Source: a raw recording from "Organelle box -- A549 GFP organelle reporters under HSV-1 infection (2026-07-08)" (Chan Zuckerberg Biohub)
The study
Live A549 human lung adenocarcinoma cells, each well carrying one GFP-tagged organelle marker (SEC61B, TOMM20, TOMM70, PEX3 or ATP1B3), are left uninfected or infected with mCherry-tagged herpes simplex virus 1 at MOI 3 and imaged every 3 h on a spinning-disk confocal.

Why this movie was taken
It is one of 32 infected fields (wells B4, C4) filmed with the PEX3 marker, alongside 18 uninfected fields (A4, D4), so that organelle and cell appearance can be compared with and without virus. It was not chosen for what it shows. Four panels of one field: top left, GFP-PEX3 (peroxisomes), a maximum projection that may not span the full cell depth; top right, label-free phase, one plane; bottom left, viral mCherry, which fills infected cells, one plane; bottom right, Hoechst (DNA), one plane. 0.351 µm per pixel. Seven frames, at 0, 3, 6, 9, 12, 15 and 18 h after virus was added; cells can move, divide or detach unseen between them. Fluorescence has fixed contrast and gamma 0.7; the brightest parts can saturate. Bleaching, drift and focus are uncorrected.

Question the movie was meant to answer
Over 18 h after virus addition, do the viral signal, peroxisomes, nuclei and cell shape change, and if so when and in which cells?

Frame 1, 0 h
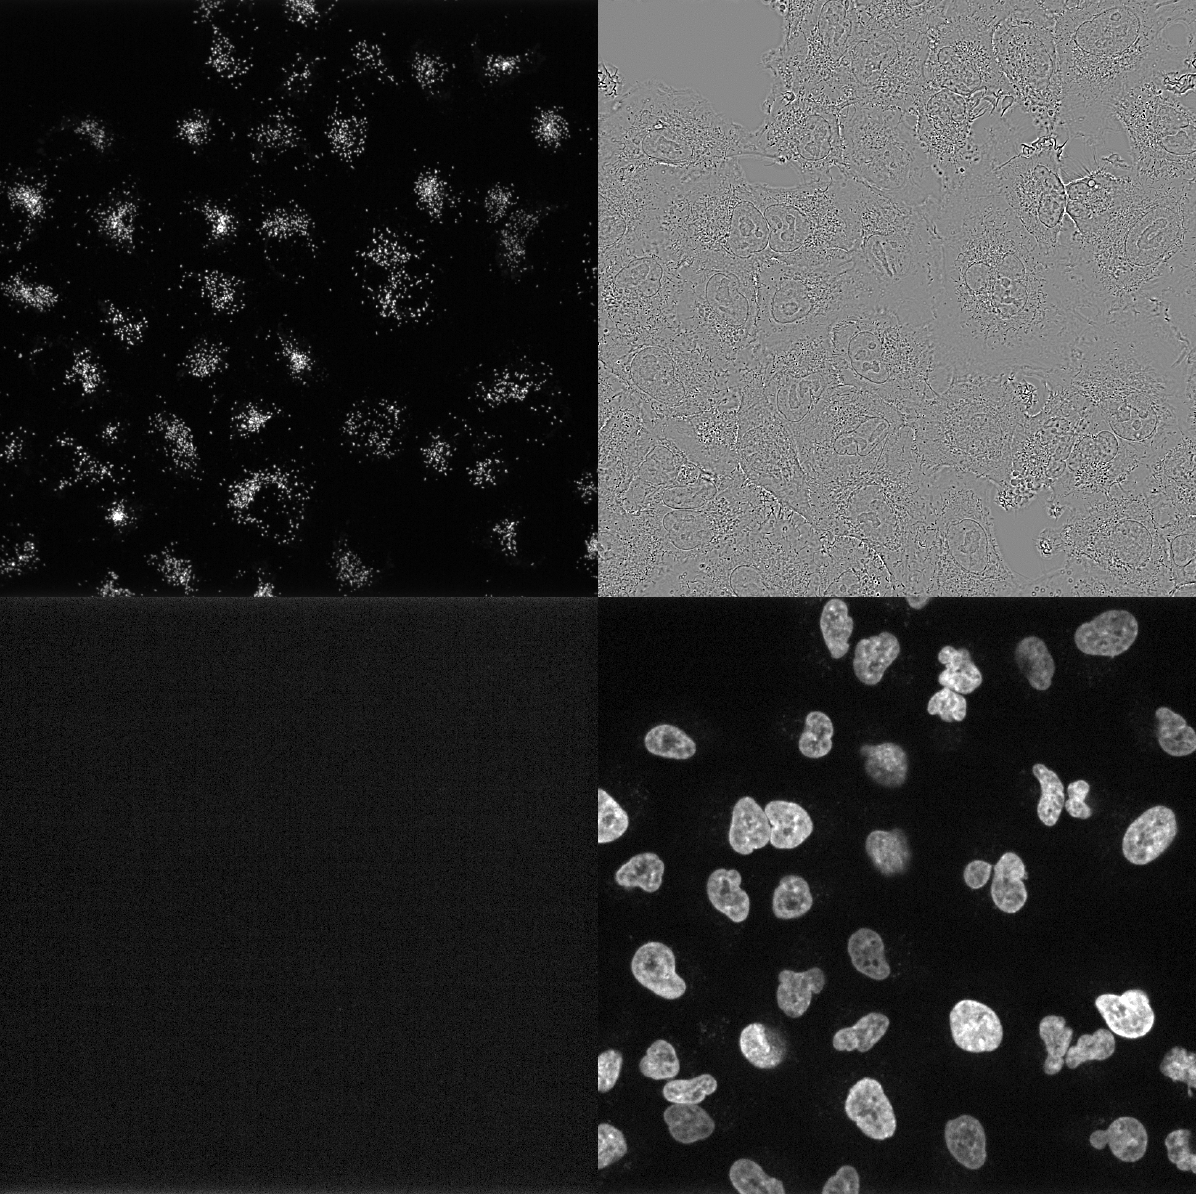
These A549 lung epithelial cells grow as a flat, nearly continuous sheet. Each carries GFP-PEX3, a membrane protein that helps insert other proteins into peroxisomes, the organelles that break down very-long-chain fatty acids, handle hydrogen peroxide and begin ether-lipid synthesis. Peroxisomes also host the antiviral adaptor MAVS, and in other work herpesviruses have been found to remodel them, so the experiment asks whether HSV-1 changes their number, brightness or placement. HSV-1 normally delivers its genome through nuclear pores, expresses genes in successive waves, replicates its DNA in nuclear compartments and displaces host chromatin. At MOI 3 most cells should receive virus, though not all at once.

At 0 h the cells look uninfected: no mCherry rises above background, as expected before viral genes have had time to be expressed, so this cannot show which cells have taken up virus. Peroxisomes are discrete puncta gathered around nuclei, packed to one side in some cells and spread in a loose ring in others, a baseline variety that any viral effect must exceed. Nuclei are in interphase, with textured chromatin and dark nucleolar gaps; several are already lobed or closely paired, so irregular shape alone will not indicate infection. Cells remain spread, with only a few gaps in the sheet.

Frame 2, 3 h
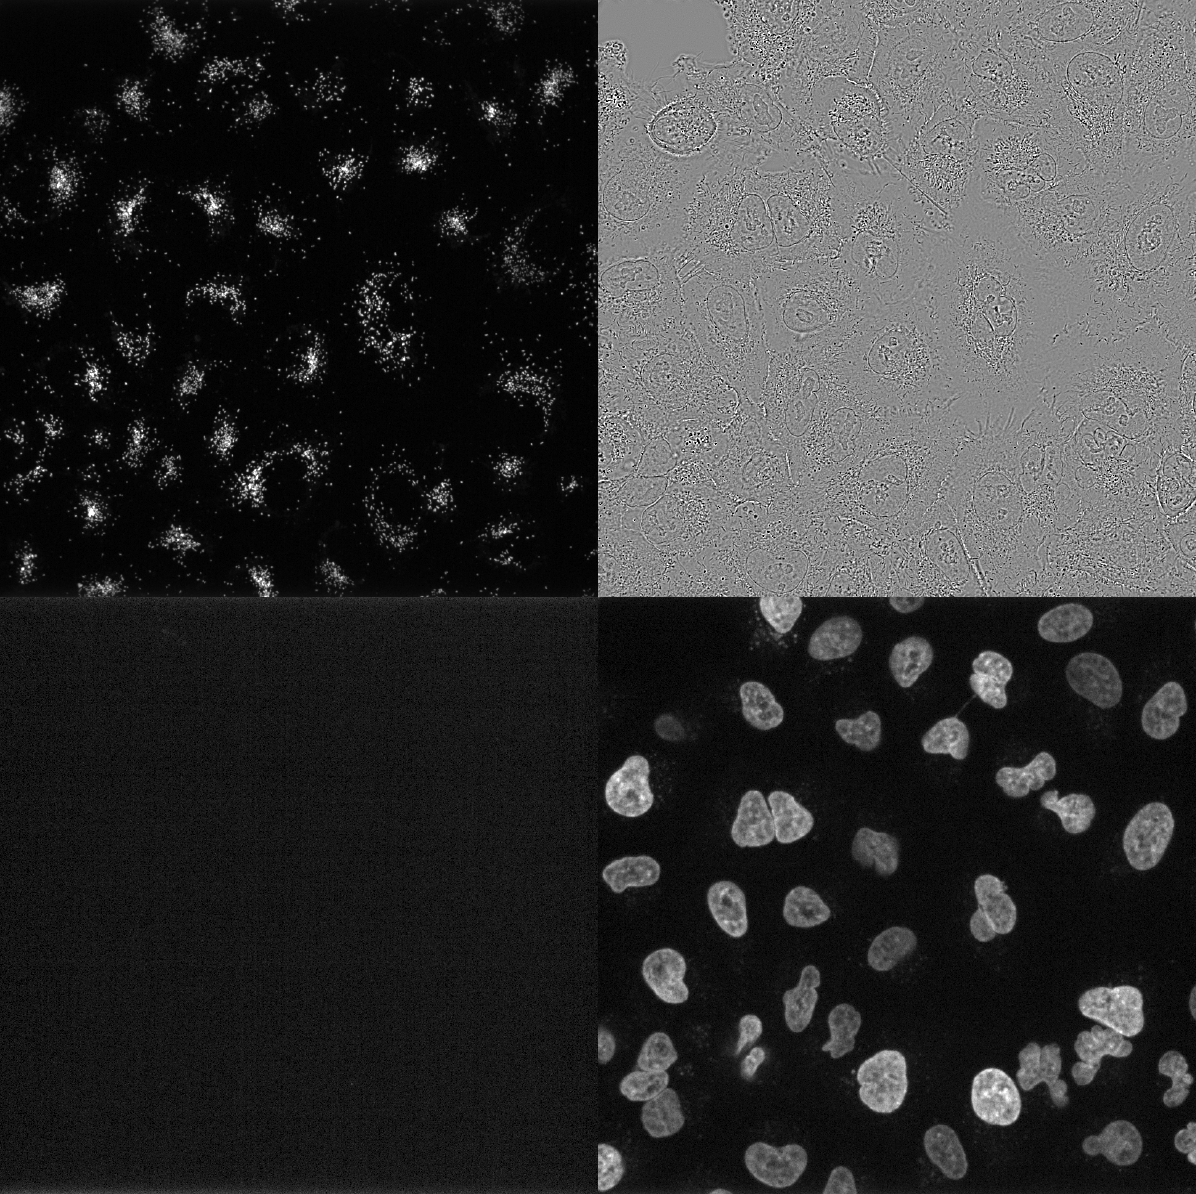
Viral gene expression has not become detectable: mCherry is still at background in every cell. That fits the lag for entry, transcription and reporter maturation, but does not show which cells carry virus. The sheet behaves mostly like a living, motile epithelium, with cells advancing into the open gaps, which have shrunk from about 8% to 4% of the field. One bright nucleus has apparently been replaced by two small, compact nuclei, probably daughters of an unseen division. A closely paired set of nuclei has moved apart, leaving a thin DNA thread between them, most likely a chromatin bridge from faulty segregation rather than a viral effect.

Peroxisomes remain discrete and arranged much as at 0 h, in crescents beside some nuclei and loose scatters or rings around others. The two neighbours with abutting nuclei each keep a crescent, and peroxisomes are no more crowded across the field, so individual differences look like ordinary microtubule-based positioning in moving cells rather than an early viral effect. One cell beside the gap has rounded up, and its nucleus looks faint, probably partly because it has risen out of focus. Mitosis, detachment or early injury could explain it.

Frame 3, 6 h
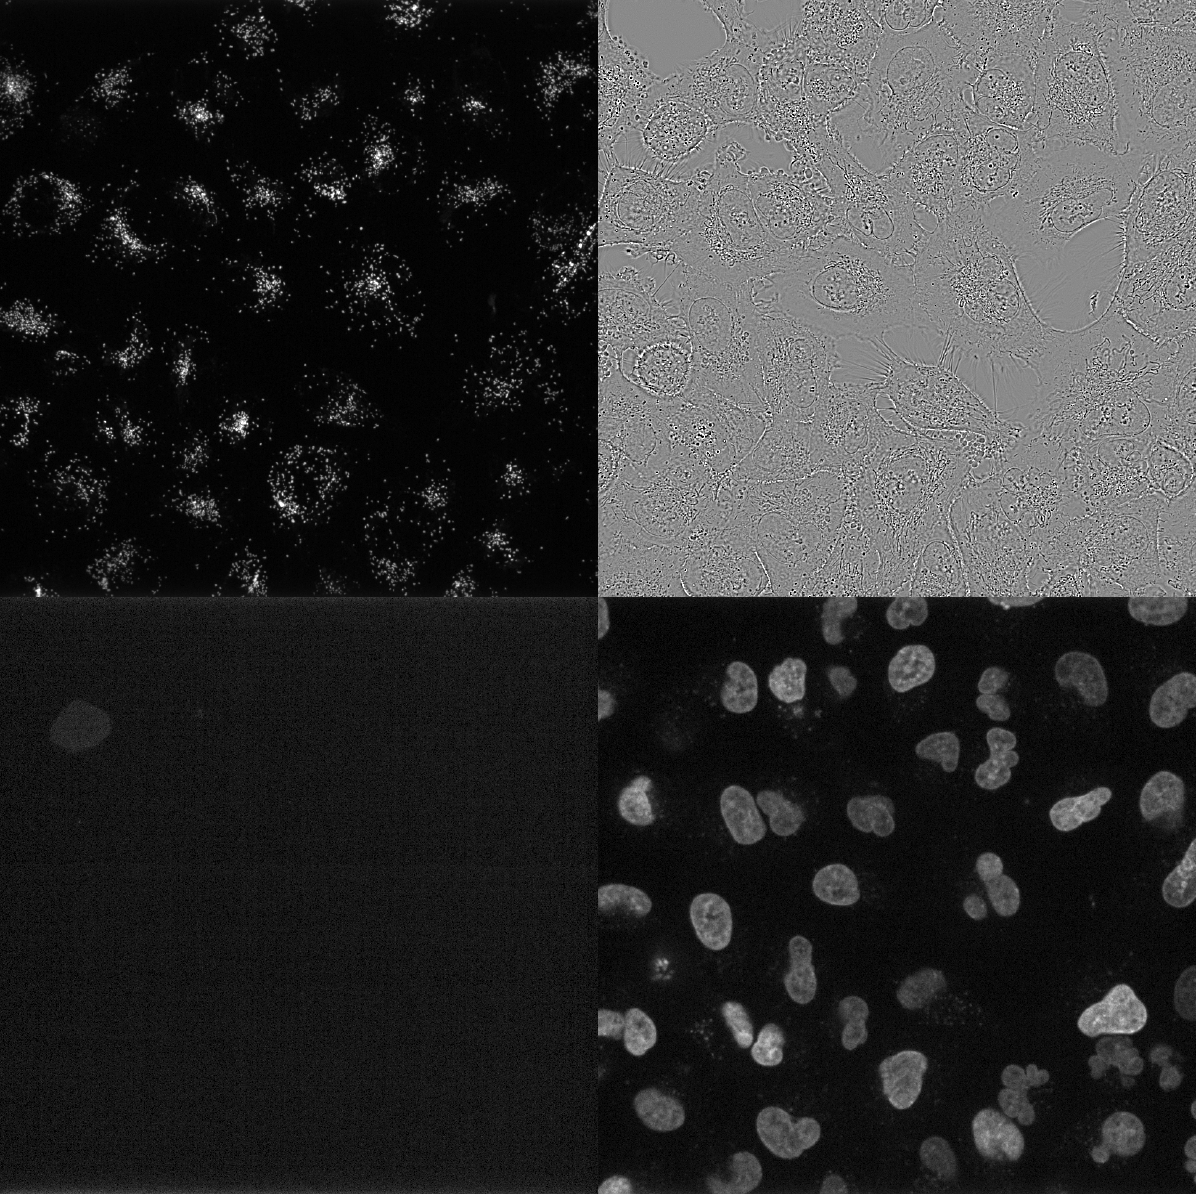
The sheet begins to lose its hold on the substrate before viral expression is visible in most cells. New gaps open between cells that were in contact at 3 h, bordered by taut, curved edges and long retraction fibres. Early viral action is possible, because at MOI 3 most cells should carry virus, but this field alone cannot separate it from culture stress or lost neighbours.

The first mCherry signal appears in only one cell: the rounded cell beside the upper gap, already rounded at 3 h. The signal is weak and fills the cell evenly, as expected for early viral reporter expression. Its Hoechst signal has almost vanished, and its GFP is a faint haze with few clear peroxisomal puncta. Rounding may have lifted its nucleus out of the single Hoechst plane, though a dying or autofluorescent cell could look the same. Persistent rounding without daughters makes mitosis, suggested at 3 h, less likely.

A second cell, without mCherry, has rounded up and shows a small cluster of bright DNA specks. This could be apoptotic fragmentation or condensed chromosomes caught partly out of focus.

The small paired nuclei have enlarged, supporting their reading as post-mitotic daughters. Peroxisomes still form crescents, clouds and rings in mCherry-negative cells, with no shared shift.

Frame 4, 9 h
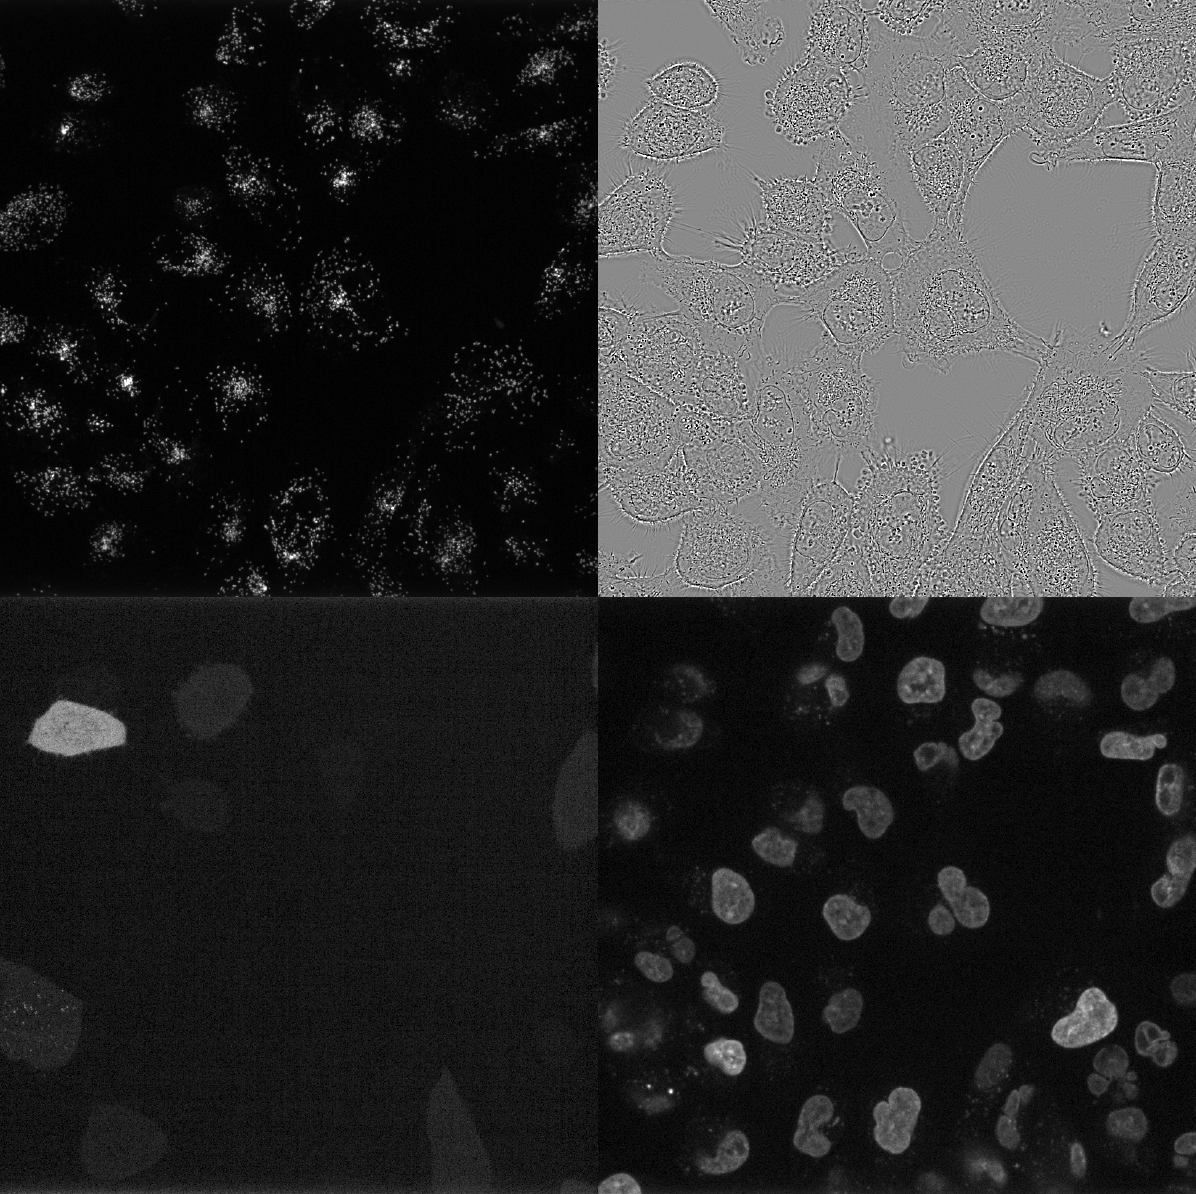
Viral gene expression now spreads through the sheet unevenly: one cell shines with mCherry and about eleven others show fainter signal, some barely above background. In other work, HSV-1 reporter onset varied by more than 3 h between cells even at higher MOI (PMC5671993). The brightest occupies the place of the 6 h positive cell, now angular, attached and holding a tight peroxisome cluster, so it was probably alive and infected then rather than dying. The faint left-edge cell already contains scattered bright mCherry specks, perhaps viral assemblies or lysosomes.

The retraction that began by 6 h has widened, with open gaps growing from about 5% to 18% of the field and cells trailing spiky retraction fibres. Loss of adhesion from infection is plausible. mCherry-negative cells pull back too; they may be infected without detectable reporter, or responding to lost neighbours or tension.

A few nuclei, with or without mCherry, have dark interiors. One belongs to a small, faintly positive cell lying against a large mCherry-negative cell with a single solid nucleus. Viral compartments displacing chromatin could do this, as could focus; dim Hoechst alone says less, because rounded cells leave the plane.

Two small nuclei now lie where the DNA specks were, favouring mitosis over apoptosis there. Peroxisomes remain punctate, clustered or scattered in positive cells, with no consistent shift.

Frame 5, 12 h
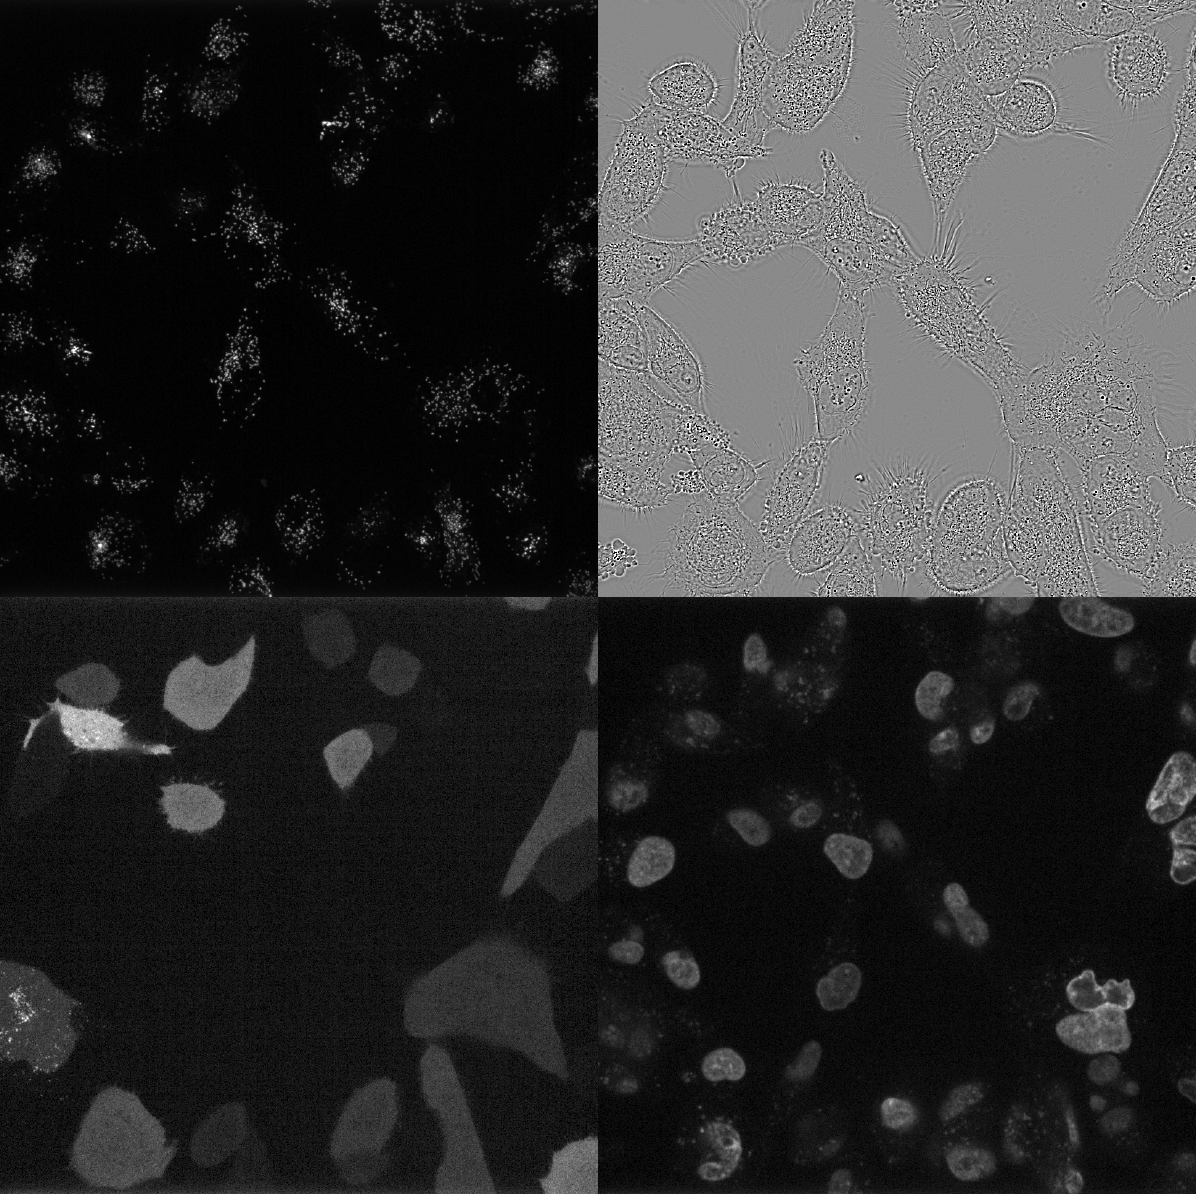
Viral gene expression has moved from scattered to widespread: roughly twenty cells now contain mCherry, against about twelve at 9 h, and the earlier dim cells have brightened. Late starters are probably catching up after the initial inoculum, though 12 h could also allow some spread from neighbours.

Nuclear damage is now clearer. In two positive cells near the right edge, chromatin is pushed into rims and strands around dark interiors, as expected when viral replication compartments expand. The large cell that was mCherry-negative with one solid nucleus at 9 h is now positive and holds a second, hollow, crumpled nucleus against the solid one, while the small hollow-nucleus cell that lay against it is no longer separate. Fusion of the two is the likeliest reading, although overlap or unseen movement is possible.

The sheet has retracted into narrow bridges and islands, including central cells without detectable mCherry, so reporter level still does not predict shape.

Peroxisomes stay discrete, but GFP-PEX3 now totals about half its 0 h level across the field, and puncta are dimmer in strongly positive cells than in negative ones. Uninfected fields show no such fall, so bleaching is not enough; reduced synthesis in infected cells or rounding beyond the projected depth could explain it. One brightening upper cell looks hazier. The left-edge cell's mCherry specks have brightened and clustered.

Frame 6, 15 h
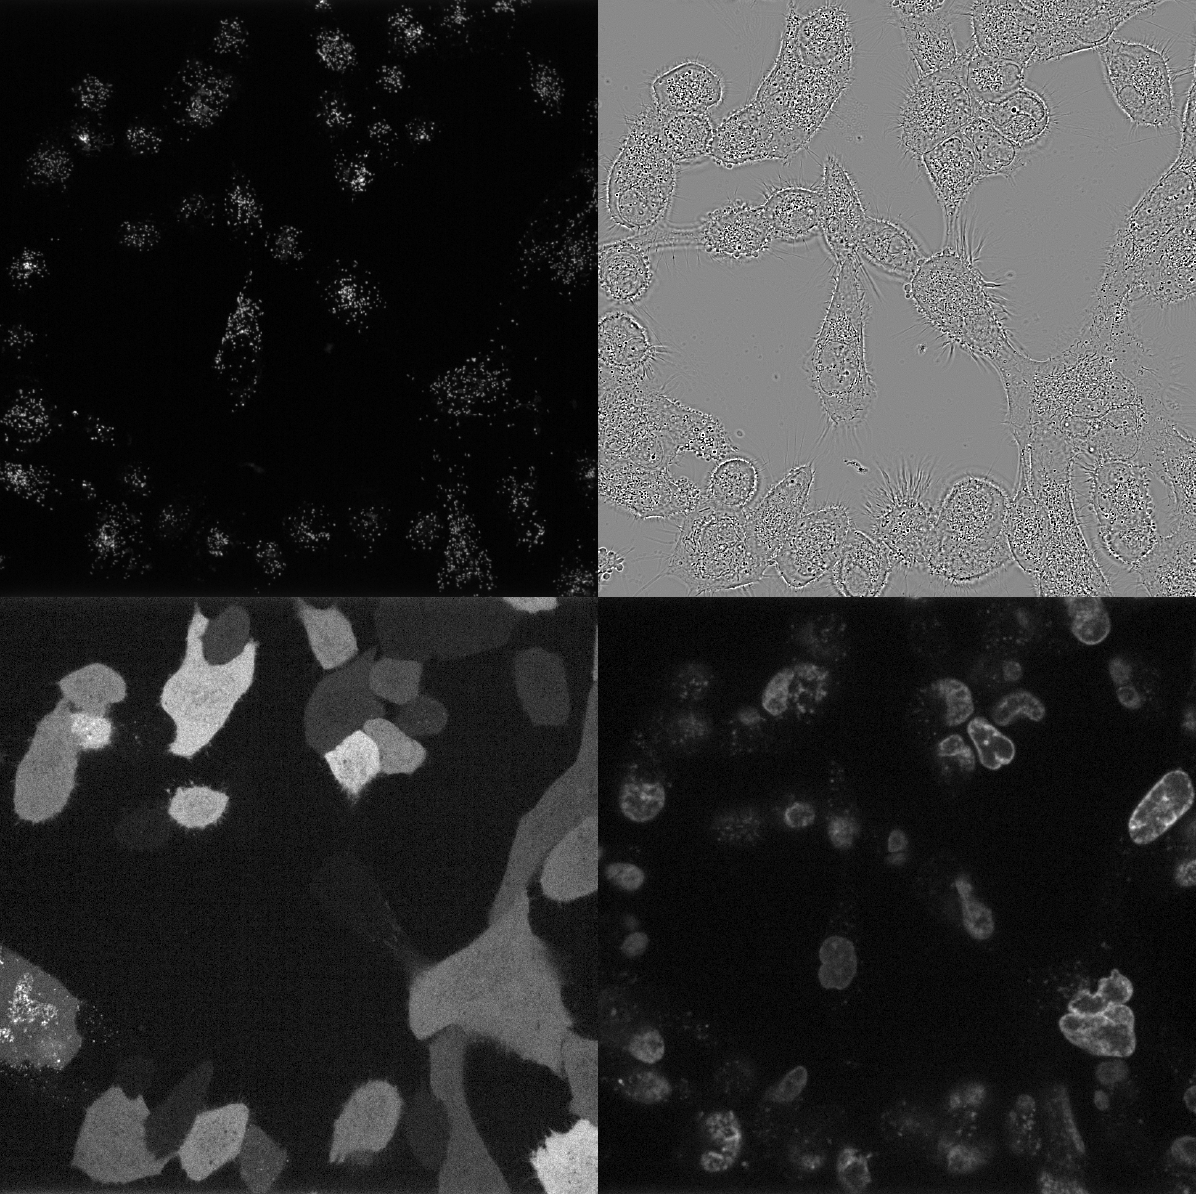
Viral gene expression now reaches most cells: about thirty contain mCherry, against roughly twenty at 12 h, and earlier positives have mostly brightened. The newest signals are faint, consistent with late starters or spread from neighbours, while several central cells remain negative.

Nuclear remodelling has advanced. In the large cell with paired nuclei, the formerly solid nucleus is now hollowed like its partner, and several upper positive cells show chromatin rims around dark interiors. Expanding viral replication compartments probably drive this. The solid, textured nucleus of the mCherry-negative central cell contrasts with them. mCherry in the large cell now appears continuous with an elongated cell above it; fusion is possible, but so are overlap and a new extension.

Many cells are more compact and rounded. The brightest at 12 h has withdrawn its long processes, suggesting further loss of adhesion, though reporter-negative cells contract too. Peroxisomes stay punctate and follow the rounded cell bodies, and the field's PEX3 signal stays near half its starting level; the mCherry-negative central cell keeps some of the brightest puncta. The hazy PEX3 cell from 12 h shows sharper puncta again, so their loss was temporary, but diffuse PEX3 remains between them; focus, cell thickness or PEX3 outside peroxisomes could give that haze. The mCherry specks have multiplied in the left-edge cell.

